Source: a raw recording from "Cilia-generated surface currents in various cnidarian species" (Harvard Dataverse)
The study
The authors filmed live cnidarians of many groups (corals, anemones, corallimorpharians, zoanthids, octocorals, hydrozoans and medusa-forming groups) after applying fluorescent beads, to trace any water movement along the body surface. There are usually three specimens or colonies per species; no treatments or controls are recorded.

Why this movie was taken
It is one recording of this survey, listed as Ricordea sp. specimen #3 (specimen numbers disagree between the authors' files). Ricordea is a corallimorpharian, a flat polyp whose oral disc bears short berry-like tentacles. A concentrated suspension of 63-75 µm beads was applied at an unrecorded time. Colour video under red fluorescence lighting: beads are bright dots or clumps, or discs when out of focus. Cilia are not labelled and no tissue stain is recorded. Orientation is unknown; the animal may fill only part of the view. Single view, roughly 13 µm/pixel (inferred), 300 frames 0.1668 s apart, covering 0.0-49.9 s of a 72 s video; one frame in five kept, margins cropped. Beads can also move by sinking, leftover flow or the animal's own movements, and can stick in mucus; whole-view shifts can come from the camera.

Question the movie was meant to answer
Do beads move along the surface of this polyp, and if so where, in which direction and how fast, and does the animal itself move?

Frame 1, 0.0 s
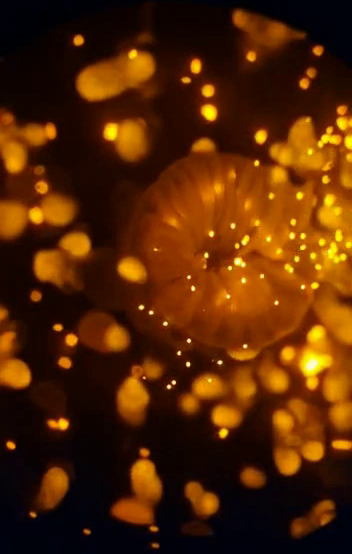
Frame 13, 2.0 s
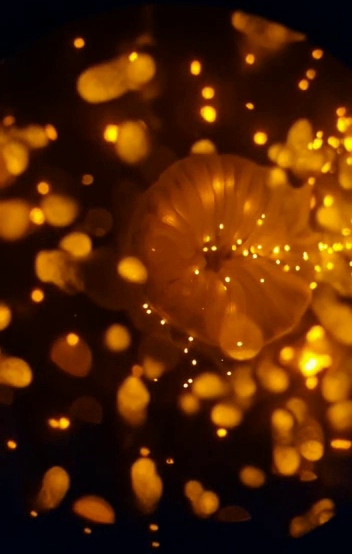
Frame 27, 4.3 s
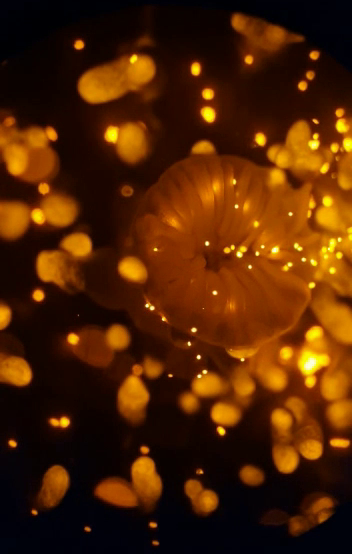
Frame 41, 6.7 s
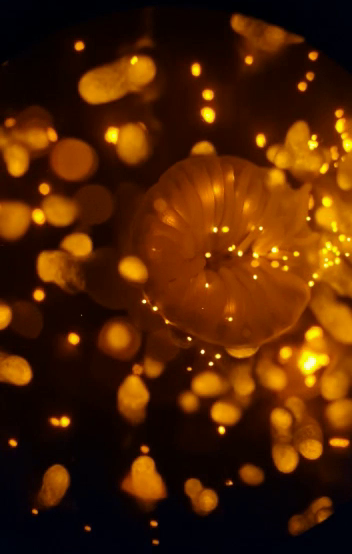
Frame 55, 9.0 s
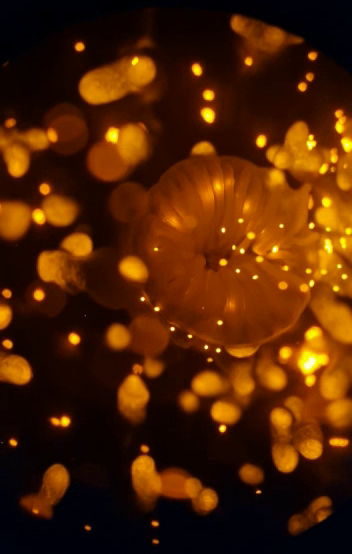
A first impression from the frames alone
Two trapped beads act as local clocks with different, persistent cycles. The notes measured a bead that surfaces and sinks every 3.2 s on the far ribs throughout. In the close-ups the flank bead alternates between a bright dot and a dim streak or faint point until the end, on a longer and apparently less even cycle. No rib movement accompanies either. Two adjacent furrows with different periods argue against one rocking body movement or camera oscillation. Inference: each furrow may hold a standing ciliary roll, with its period set by furrow size and local ciliary speed. Corals are known to make ciliary vortices over the surface, but eddies confined to furrows of a mouth cone would be a finer structure.

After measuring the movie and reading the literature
Beads circle in separate pockets around Ricordea's mouth
In one Ricordea polyp, three tracer glows near the mouth keep circling in fixed places, at about 3.3, 4.3 and 4.4 seconds per turn, and one of these places has a circling bead in a second recording of what looks like the same polyp.

Two things first: whether cilia drive these beads, and whether they lie inside the gut, could not be tested from this archive. And everything positive comes from what appears to be one polyp.

A Ricordea polyp has a ribbed cone around its mouth. Most beads stream over it and leave. A few stay. The bead on the far ribs cycles every 3.25 s (SD 0.16, 15 cycles) and the flank bead every 4.37 s (SD 0.28, 10 cycles). They slip by 3.7 cycles in about 45 s, while tentacles show no such rhythm, so one shared body, camera or lamp oscillation is ruled out. A third site the reader missed, visible only as a diffuse glow, circles at 4.25 s, nearly in step with the flank. Thus periods differ between some sites, not all.

The far bead travels down a dark rib edge as a sharp dot, slips behind it and climbs back blurred, a loop of about 0.15 mm. Taken cycle by cycle, all three sites turn the same way on screen in 35 of 35 cycles. This is circulation rather than flicker for the far and third sites. The flank loop is smaller than the bead, so spinning or nodding there remains open. Neighbouring rib patches move by at most 0.24 px.

The movie labelled specimen 2 looks like the same polyp turned by 42 degrees. At the far-rib place a bead circles every 4.78 s, same sense in 6 of 6 cycles. The Imaris take gives one complete loop there, suggestive only. Another bead in specimen 2 cycled and then stopped. So a pocket can last between recordings, yet its pace changes: 3.25 s here, 4.78 s there, and all three sites here quicken by about 15%. Furrow size alone cannot set the period, and 'clock' is too strong a word. Timing drift was not excluded for the quickening.

My explanation is standing recirculation in separate pockets (0.8), more likely in gut compartments between mesenteries than in outer furrows (0.6), because one bead passes behind tissue and another site is only a glow. An overhanging outer groove could look alike, and bead colour did not decide it.

In the passages read, the source paper describes only Ricordea's surface currents. The nearest work is ciliary flow inside black coral gut cavities, then stationary vortices on Porites. What is left as new is lasting orbits at fixed rib sites in a corallimorpharian. Focus stacks through the ribs, ciliary arrest and more polyps would decide it.

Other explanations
1) Rolls in outer furrows (first reader). For: coral surface vortices of 200-500 um are known and ribs overhang. Against: third orbit purely diffuse, bead hidden behind an edge. About 0.25.
2) Rocking body, camera or lamp. Against: two periods slipping 3.7 cycles, quiet tentacles, one-way loops. Under 0.03.
3) Tethered bead nodding or spinning in place. Against for far and third: loops of 8-12 px, one sense in 25/25 cycles. Not excluded for flank, whose loop is smaller than the bead: about 0.3 there.
4) Rhythmic muscle pumping. Against: loops rather than back-and-forth, rib movement at most 0.24 px. About 0.07.
5) Frame-timing drift for the shared speed-up. Cannot give different periods; not excluded for the speed-up.

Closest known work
PMC13319206 (opened, passages), black corals: bidirectional ciliary flow inside gut cavities at 0-300 um/s, and outer vortices turning in about 6 s. Same: ciliary recirculation at similar scale. Different: other order, no trapped beads, no separate periods by compartment.
PMC7200650 (opened, passages), Porites: stationary outer vortices of 200-500 um, lost on ciliary arrest. Different: open surface, stony coral.
PMC13111671 (opened, passages), source paper: Ricordea surface currents only.
LEFT AS NEW: lasting orbits at fixed rib sites of a corallimorpharian, with different and drifting periods.

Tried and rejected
COUNTED AGAINST: glows at (219,186) and (277,249) have uneven cycles (SD about 0.9 s) and are not counted. In 'specimen 2' several other glows show no steady cycle. Bead colour failed as an inside/outside test. The whole-field line search did not pick out the Imaris site, and its regular part is two peaks. Rib patches beside the far bead show a small component, 0.24 px.
OWN ERRORS: first windows in 'specimen 2' missed the beads, corrected in a check.
PROCESSING: one frame in five still gives 19-26 samples per cycle, and images move smoothly between frames, so thinning did not create the loops. Projection flattens them: true shape, depth and speed are unknown, and turning sense is only that on screen. Phase-averaging could invent a smooth loop, but single cycles give the same sense 35/35. Only 50 of 72 s were seen. 'Specimen 2' has compression glitches.
NOT DONE: period against furrow width (too few sites), arrest, small tracers.

